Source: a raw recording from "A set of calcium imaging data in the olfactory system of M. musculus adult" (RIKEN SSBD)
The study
In vivo two-photon GCaMP imaging of sensory neurons, their axon terminals in olfactory bulb glomeruli, and mitral/tufted cells, comparing activity during nasal airflow (natural breathing, artificial sniffing or continuous flow) and during odors at several dilutions.

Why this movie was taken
It is one trial of a concentration series with odor mixtures and a blank, in a living, tracheotomized mouse. GCaMP3 (brighter when calcium rises) is in mitral/tufted cells, probably their dendrites in glomeruli (inferred). Odor: mixture containing guaiacol, 1:2700, read from the file label; proportions unknown. Artificial sniffing, one cycle per 0.6 s (inferred). Stimulus times are not recorded; onset at about 55 s is inferred from other trials, offset unknown. Both panels show the same 509 x 24 µm strip. Top: fluorescence, fixed contrast, lightly smoothed. Bottom: dF/F against the mean of 48-53 s, 4 µm blur: black no change, red +30%, yellow +80%, white +150% or more, blue -25%, cyan -50%. 207 frames, 0.106 s apart, each the mean of 3 scans, from 48.0 to 69.8 s of a 73 s recording. No motion or bleaching correction, so drift or movement can also change dF/F. The recording was not chosen for its content and may be uneventful.

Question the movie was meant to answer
Does mitral/tufted cell calcium change during this odor trial, and if so where along the strip, when and in which direction, and does it follow the sniff cycle?

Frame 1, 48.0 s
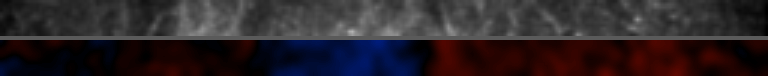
Mitral and tufted cells, the output neurons of the olfactory bulb, are idling here before the odor, but their calcium is not uniform along the strip. GCaMP3 fills a mesh of fine processes, probably the apical dendritic tufts that branch inside glomeruli. Each glomerulus gathers axons from sensory neurons carrying one receptor type, which release glutamate onto these tufts, while periglomerular and other interneurons inhibit or shape the response. Calcium enters the dendrites through voltage-gated channels and NMDA receptors, so the reporter follows excitation, smoothed by its slow kinetics. Airflow alone can drive some sensory neurons, so artificial sniffing may impose a rhythm even in clean air; the guaiacol mixture will test whether odor adds to, suppresses or retimes it.

In this frame, a central stretch about 100 µm long, near the size of a glomerulus, sits modestly below its own 48–53 s average, while the neuropil on one side lies slightly above its average with a fairly sharp border between them. That border suggests separate glomerular units at different points of a sniff-linked or spontaneous fluctuation. One frame cannot tell these apart, nor exclude tissue movement; a repeat every 0.6 s would favour sniff coupling.

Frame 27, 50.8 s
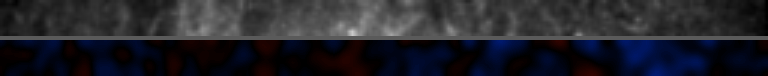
Before the expected odor, mitral/tufted dendrites already fluctuate in local units that take turns. The central stretch, below its average at 48.0 s, swings about 7% either side of it, while the neuropil beyond the sharp border swings by a similar amount almost exactly out of step: central high and outer side low at 49.4 s, both reversed by 49.8 s. At 50.8 s the pattern is passing through its midpoint, so contrast has nearly vanished. No lasting gain or loss of calcium is seen.

The alternation repeats every 0.60 s, matching the artificial sniff cycle. Airflow probably drives the sensory inputs to these glomeruli at different delays; in other work, receptor neurons respond to pressure changes in the nose as well as to odor (PMC8007577). Periglomerular and short-axon cell inhibition may sharpen the alternation.

The border stays fixed, whole territories change together and the tissue shifts sideways by no more than about 0.1 µm, which favours glomerular calcium signals over sideways movement. Rhythmic movement in depth is not excluded by these frames.

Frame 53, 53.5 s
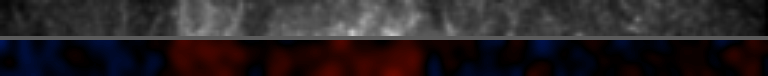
Before odor is expected, the mitral/tufted tufts keep alternating between territories, with no lasting rise or fall in calcium. The central neuropil and the narrower, brightly labelled compartment beside it, possibly a second glomerulus, crest together about 5% above average at 51.2 s and again near 51.7-51.8 s, with a dip between. They then fall to 6-8% below average at 52.1 s while the dendrites beyond the sharp border rise. Those dendrites are low again by 53.1 s, and both central units are up at 53.5 s.

Every 0.6 s cycle repeats this order at the same phases and size, so sniff coupling is well supported. Airflow-driven receptor input, arriving at different delays, could produce this.

The drops of under half a second do not by themselves exclude calcium: in heart cells GCaMP3 decays in about 0.2 s (PMC4630588), and these swings are small. The central processes do gain a little contrast at their peaks, so movement in depth remains possible, though sideways movement is negligible. A sustained odor response should stand out from this swing.

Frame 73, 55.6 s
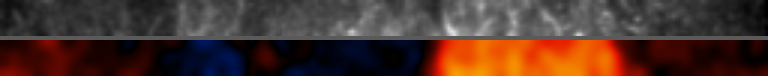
One group of mitral/tufted tufts is now strongly excited, probably by the odor's arrival. Just beyond the sharp border, a stretch about 120 µm long is slightly below baseline at 55.3 s and roughly 50-60% above it at 55.6 s. GCaMP3 brightens in both its fine processes and the neuropil between them, and the rise stops abruptly at both ends, as expected of a single glomerulus. Its receptor neurons probably release glutamate onto all its tufts together; in other studies, dendritic glutamate and gap junctions help recruit sister cells.

On a 0.6 s cycle, this is the sniff phase of 53.8 s, when the same tufts rose only slightly. The odor therefore probably amplifies one sniff's drive, and movement cannot readily explain so large a rise with its processes still in place. The central dip matches that earlier phase, so it is not evidence of inhibition. A weaker rise at the strip's far end, beyond the central compartments, could be a second response, but needs repeating.

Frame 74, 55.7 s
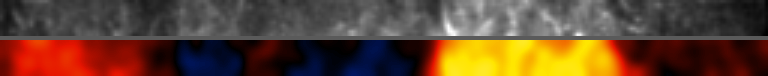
A second group of mitral/tufted tufts is now joining the first, so the odor-timed response involves at least two separate territories. At the strip's far end, beyond the central compartments, calcium climbs from about 7% to nearly 30% above baseline within 0.1 s, strengthening the earlier suspicion of a second response. In the first glomerulus calcium is still rising, to about 75%, but its edges have not spread.

The two territories are separated by dendrites that stay near or slightly below baseline, which argues against excitation spreading along the tissue and favours separate receptor inputs. The far-end rise trails by only about 0.1 s. Its receptors could be reached or driven to threshold slightly later, or its cells could meet more interneuron inhibition at first. Weak odor binding is a poor explanation, because this group responds about as strongly in a trial with the mixture three times more dilute, and slightly even in a blank trial. The central units show only their small sniff-phase dip, so odor inhibition remains unproven. Whether both signals fall before the next sniff will show how far they follow the cycle.

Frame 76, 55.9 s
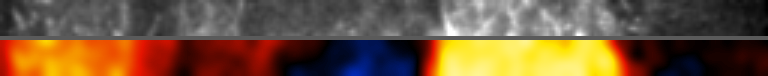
Both odor-responsive groups of mitral/tufted tufts are still gaining calcium, but their time courses are separating. The first glomerulus goes from about 75% to 100% above baseline, with most of the gain by 55.8 s, so it is nearing a peak; its excitatory drive is probably waning as receptor input fades or periglomerular inhibition builds, though GCaMP3 lag blurs the timing. The far-end group climbs steadily to about 55%, confirming a substantial second response.

Dendrites bordering the far-end group now rise about 20-30%, perhaps through weaker activation or out-of-focus light from it. The narrow compartment rises to about 12%, somewhat more than at this sniff phase before odor.

The central neuropil, however, averages slightly below baseline, and 7-10% below on the side toward the first glomerulus, where the 0.6 s cycle predicts a crest of about 6-7% above. Its usual airflow response is missing on this sniff. The same omission occurs at odor onset in trials at 1:900 and 1:8100, which makes chance or movement unlikely. Brief odor-driven inhibition through interneurons could explain it, as could receptor input shifted to a later phase.

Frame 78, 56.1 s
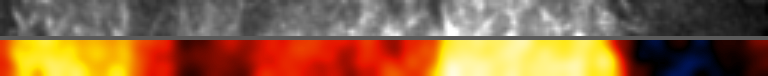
A third group of mitral/tufted tufts is now recruited, so odor appears to engage neighbouring glomeruli in sequence within one sniff. The central neuropil climbs from slightly below baseline to about 7% above at 56.0 s, then to about 30% by 56.1 s, across its roughly 100 µm. Spread from the first glomerulus is unlikely, because that unit gains little (to about 110%) and the rise does not sweep outward from the border.

The excitation comes late for the old rhythm: before odor, the central group would have crested near 56.0 s and already be falling by 56.1 s. Odor has therefore changed the timing of its drive within the first sniff, suppressing or skipping the expected airflow crest and then exciting the tufts strongly. Delayed receptor input is probable, perhaps held back briefly by interneurons; calcium in the output dendrites cannot separate these.

The far-end group keeps climbing, to about 80%. The narrow compartment pauses near 15% while the central group jumps, so the two no longer rise together. None of the strongly responding groups has yet begun to fall.

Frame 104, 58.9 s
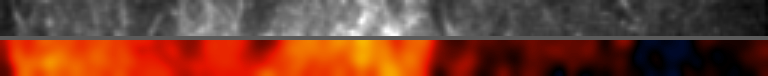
Mitral/tufted activity is shifting between glomeruli over several sniffs. The first glomerulus is re-excited by each sniff, but less each time: its crests shrink from about 110% above baseline at 56.1 s to 93, 61, 41 and 26% by 58.6 s, with troughs between, and it is near 10% at 58.9 s. Repeated crests show that this is a fading per-sniff response, not GCaMP3 decaying after one burst. Meanwhile the central group crests at about 80% from 56.9 to 58.1 s and falls to about 40% between sniffs; the far-end group pulses too, its crests easing from 87% to 60%. Odor must still be present to drive these neighbours, so receptor adaptation or local inhibition probably silences the first glomerulus selectively. In other work the bulb's output adapts even when receptor input holds steady (PMC8474650).

The narrow compartment now responds as well, cresting near 45% at 56.4 and 57.0 s and near 30% by 58.8 s. Its crests trail the central group's by about 0.15 s, whereas before odor the two rose together. The central group's reversal of phase, with large pulses and no sideways shift of the tissue, makes movement a poor explanation. Dendrites beyond the first glomerulus only swing a few percent around baseline with the sniffs, so inhibition there is not evident.

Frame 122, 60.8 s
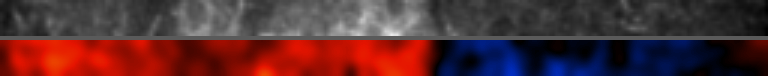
Excitation of the mitral/tufted tufts is weakening but still follows the sniffs. Calcium in the central group crests at about 70% above baseline at 59.3 s and 64% at 59.8 and 60.5 s, with troughs of about 36, 32, 32 and then 26% between. Crests and troughs decline together, so the swing hardly changes while the excitation beneath it ebbs slowly: each sniff still brings receptor input. The far-end group swings in step with the central group and declines similarly.

The narrow compartment fades too, from crests of about 30% to 23%. Its crests come about 0.15 s after the central ones, on their falling side. Before odor the two rose together, so odor has retimed the central group by nearly half a cycle and the narrow one by much less. A movement common to the strip would not shift neighbours by different amounts, and the tissue shows no sideways rhythm above about 0.05 µm, so calcium is the better reading.

The first glomerulus slips from about 10% above to 7% below baseline at 60.8 s, but part of that last value is its sniff trough; averaged over a sniff it is only 2-3% below. Inhibition from periglomerular cells or adapted receptor input is plausible. The dendrites beyond it merely reach their usual trough.

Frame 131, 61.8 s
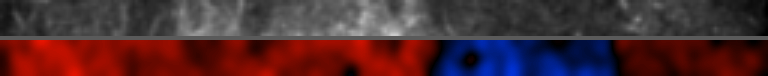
Odor-driven excitation is now collapsing across the strip, probably because the odor has ended. The central mitral/tufted tufts are recruited strongly by one more sniff, from about 26% above baseline at 60.8 s to 57% at 61.1 s, then fall to 22% by 61.4 s. The next sniff brings only a feeble crest, 28% at 61.5 s, and calcium is down to 16% by 61.8 s. The far-end group loses its usual crest on the same sniff and sinks from 38% to 20%. Two groups with different histories failing together about 6 s after onset is better explained by odor withdrawal than by separate adaptation; trials at 1:900 and 1:8100 also end after about 6 s, though no stimulus record confirms it.

The first glomerulus stays about 10% below baseline, while the dendrites beyond it rise to 8-9% above, higher than any crest during the odor. The deficit ends at the same outer edge as that glomerulus's odor response, so shared drift is an unlikely cause. Interneuron inhibition, or adapted receptors losing their airflow-driven activity, could silence this unit selectively; neither is shown directly.

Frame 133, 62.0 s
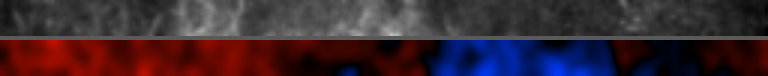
Calcium in the central mitral/tufted tufts is draining away without another sniff crest, from about 16% above baseline at 61.8 s to 5% at 62.0 s. At this sniff phase, 0.6 s earlier, it was still about 22% up, so the excitation that bridged sniffs has nearly run out. The steady fall is quick, but it is the continuation of a decline already under way and needs no movement to explain it.

Meanwhile the narrow compartment rises by 61.9 s to about 19%, then eases to 14%. It keeps a sniff swing close to its pre-odor phase, whereas the central group shows neither its odor-timed nor its old rhythm in these frames. The far-end group slips to about 15%, staying more excited than the central group.

The first glomerulus sits about 12% below baseline, while the outer dendrites fall back to about zero, as this low phase predicts. The deficit is thus confined to that glomerulus and is not part of the neighbours' sniff swing; inhibition and lost airflow drive remain possible causes.

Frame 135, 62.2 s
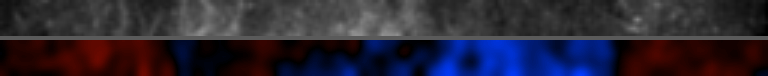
The sniff-by-sniff odor drive to the central mitral/tufted tufts has now failed. They slip from about 5% above baseline to 3% below by 62.2 s, and the crest that their odor-timed rhythm would bring about now does not appear in these frames. The narrow compartment drops faster, from about 14% to zero, mostly by 62.1 s, while the outer dendrites rise to about 6%. That opposition between narrow and outer units is the pre-odor pattern, as at 52.1 s, so airflow is again pacing them in their usual order.

The narrow compartment's fall is no faster than some of its pre-odor swings and can be read as the same sniff-linked calcium change. The far-end group weakens to about 7% and remains the last clearly excited group.

The first glomerulus deepens slightly to about 14% below baseline and does not share its outer neighbours' upswing, strengthening the case for local inhibition or lost receptor drive over drift.

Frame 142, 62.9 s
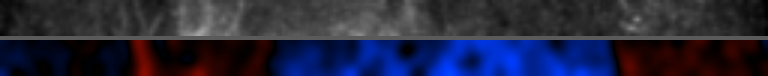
The central mitral/tufted tufts now move from spent excitation into a sustained deficit, from about 3% below baseline to about 10% below by 62.6-62.9 s. Their sniff swing has almost disappeared, with no crest at either the odor-timed or the pre-odor phase. The narrow compartment still rises to about 13% at 62.4 s and falls back near zero, and the outer dendrites crest near 10% at 62.3 s, dip at 62.6 s and recover. Airflow therefore still drives those units while the central group has lost its sniff response. Because the rhythm vanishes in one territory and persists at full size on both sides, it cannot be mainly tissue movement.

The far-end group drops to about zero by 62.6 s, ending its odor response; only a thin process-like band beside it stays about 10-15% up. The first glomerulus holds about 15% below baseline.

Both central and first glomeruli were strongly excited earlier, so adapted receptors losing airflow drive, or lingering interneuron inhibition, could explain their deficits. In other work, suppressed calcium in these cells is usually matched by reduced glutamate input (PMC8059884). A blank trial in this mouse shows no comparable deficit, which argues against drift.

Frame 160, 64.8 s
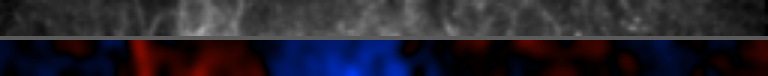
The first glomerulus's mitral/tufted tufts are now recovering from their long deficit. Calcium goes from about 17% below baseline at 63.2 s to crests of about 10% below at 63.4 s, 2% below at 64.1 s and 6% above at 64.7 s, sinking back between them, and is near zero at 64.8 s. Each step comes with an upswing of the outer dendrites, which suggests that airflow drive is returning there sniff by sniff, as receptors recover from adaptation or interneuron inhibition lifts. Its fine processes also stand out more clearly, as they would if calcium returns to them.

The central group remains about 10-13% below baseline, with almost no sniff swing. The unit that stopped responding first is thus recovering first, so the two deficits run on separate clocks. Both deficits also occur after odor at 1:900 and 1:8100 and not in a blank trial, making drift an unlikely cause.

The outer dendrites still alternate by about 5% around zero, so sniffing has continued throughout. The narrow compartment swings between about zero and 12%, the far-end group stays at baseline, and the thin band beside it remains about 10-15% up.

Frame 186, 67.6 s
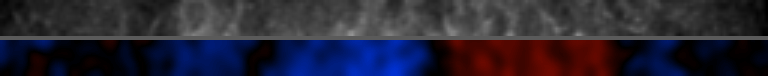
The mitral/tufted tufts of the first glomerulus not only recover but overshoot, in sniff-timed pulses. Calcium crests at about 18-20% above baseline at 65.2 and 65.9 s, then at about 16% at 66.5 s, 14% at 67.0 s and 9% at 67.6 s, falling almost to baseline between sniffs. Averaged over each cycle the excess peaks near 10-11% and is already waning. Outer dendrites swing the same way by about 5%, while the narrow compartment dips when the first glomerulus is high, as in the pre-odor alternation. Airflow drive has therefore probably returned, with temporarily raised gain, perhaps from recovered receptors or rebound after interneuron inhibition; a second odor effect is less likely, since neither other responder rises.

The central group stays about 10% below baseline on average, but a small sniff swing of 2-3% is returning from about 65.5 s, at the phase it had before odor, with crests near 66.1 and 66.7 s. Its airflow input thus begins to recover later than the first glomerulus's, in keeping with separate recovery clocks. The thin band beside the far-end group fades to near baseline by about 66.6 s, ending the last odor-related rise.

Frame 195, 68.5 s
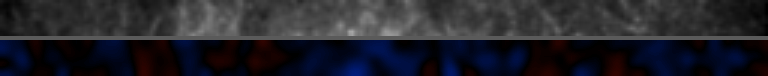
The sniff rhythm in the central mitral/tufted tufts is growing back toward its pre-odor size. They swing from about 12% below baseline at 67.7 s to 6% below at 67.9 s, sink to 13% below by 68.2-68.3 s and reach 4% below at 68.5 s, about half or more of the original swing. The narrow compartment rises with them, and both crests fall 24 and 25 cycles of 0.6 s after their pre-odor high at 53.5 s. Airflow-driven input is thus probably returning at its original phase, while the central group's average remains low.

The first glomerulus does the opposite, cresting at about 14% and then 8%, with troughs near zero. The drop at 68.5 s is thus a sniff trough, and the shrinking crests show the overshoot waning.

Its fall from 67.7 to 67.9 s resembles the swings it made before odor, so it does not require movement. The central rhythm has been lost and regained while its neighbours kept theirs, which fits returning receptor drive better than sniff-locked motion of the tissue.

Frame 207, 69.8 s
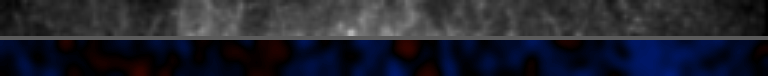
The first glomerulus's mitral/tufted tufts settle back to their ordinary range, while sniff-locked swings continue along much of the strip. They crest only about 5% above baseline at 68.8 s and at zero at 69.4 s, then dip to about 5% below. Successive crests have fallen for several sniffs, so the overshoot has run out, as receptor or interneuron gain normalises.

The central tufts crest near 68.5, 69.2 and 69.7 s, on the 0.6 s cycle. Crests now come within 2-4% of baseline, but troughs remain about 11% below, so recovery is incomplete. The narrow compartment swings in step, between about 11% below and baseline; a smaller sag of this compartment also appears late in a blank trial, so its lower average need not be an odor effect.

Outer dendrites crest near 68.8 and 69.6 s, at most about 0.1 s after the first glomerulus, suggesting slightly staggered airflow drive. The swings are again close to their pre-odor order and phases, without measurable sideways movement at the sniff rate, so they most probably report calcium, though a small depth component cannot be excluded. The larger, slower odor responses remain the firmest evidence of calcium change.

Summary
Mitral/tufted cells send apical tufts into glomeruli, where receptor-neuron axons excite them and local interneurons can restrain them. GCaMP3 reports the resulting calcium rise with a lag.

Before odor (48.0-55.4 s), neighbouring tuft territories alternated by about 7% on a 0.60 s cycle, matching the sniffs. From 55.5 s one glomerulus-sized group, about 120 µm long, was suddenly excited, reaching about 110% above baseline by 56.1 s. The far-end group followed at 55.7 s, the central group at 56.1 s and the narrow compartment clearly by 56.3 s. Every group pulsed with the sniffs. The first glomerulus's pulses shrank from sniff to sniff, to about 10% by 58.9 s, while the central and far-end groups stayed active until they collapsed together near 61.5 s, about 6 s after onset and probably at odor withdrawal.

Calcium in the first glomerulus drifted below baseline from about 60.5 s, reaching about 16% below near 63 s; the central group fell about 10% below from 62.6 s and lost its sniff rhythm. The first glomerulus recovered by 64.8 s, overshot with crests of about 20% and settled near baseline by 69.8 s. The central rhythm returned from about 65.5 s, though its troughs remained low. Receptor adaptation and interneuron inhibition are probable causes, but neither was seen directly.

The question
Yes, calcium changes. Large increases begin at 55.5-56.1 s in three separate territories, with a smaller one in the narrow compartment, while the dendrites beyond the first glomerulus respond little. The 55.7 s frame shows the first and far-end groups active; at 60.8 s the central and far-end groups remain raised while the first is slightly below baseline. Decreases come afterwards (62.9 s).

Activity follows the 0.60 s cycle before, during and after the response. The tissue shifts sideways by only about 0.2 µm in the whole movie, and the central rhythm vanishes at 62-65 s while its neighbours keep theirs, so movement is not the main source of the swing; a small depth component remains possible. A blank trial in the same mouse shows the sniff alternation but only a weak far-end rise of about 15% and no comparable deficits, and trials at 1:900 and 1:8100 repeat the main sequence. Odor is therefore very probably the cause, although stimulus and sniff times were not recorded and the blank may carry residual odor.

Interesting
1. The first responder quit early while its neighbours continued. This could mean receptor-specific adaptation or local inhibition. I am confident of the difference, unsure of its cause. Imaging receptor terminals and tufts together, with and without GABA receptor blockers, would separate these.

2. The first glomerulus went below baseline and then overshot, while the central group fell later and stayed low. Separate recovery clocks could reflect lost and regained airflow drive, or inhibition and rebound. Both deficits repeat at the other two dilutions, so confidence in them is high; the overshoot varies between trials (about 20% at 1:900 and 4% at 1:8100 averaged over a sniff, 11% here). Varying airflow after odor would test receptor drive.

3. During odor, the central group's crests moved by nearly half a sniff cycle and the narrow compartment's by much less, so the narrow crests trailed by about 0.15 s; before odor and by 67.9-69.8 s the two rose together. The central group even skipped its expected airflow crest at 55.9 s before its excitation began. The retiming repeats at 1:900 and 1:8100 and is absent in the blank, so confidence is high for the shift and low for its cause, which may be delayed input or brief inhibition. A faster indicator, recorded airflow and changed sniff rates would test it.

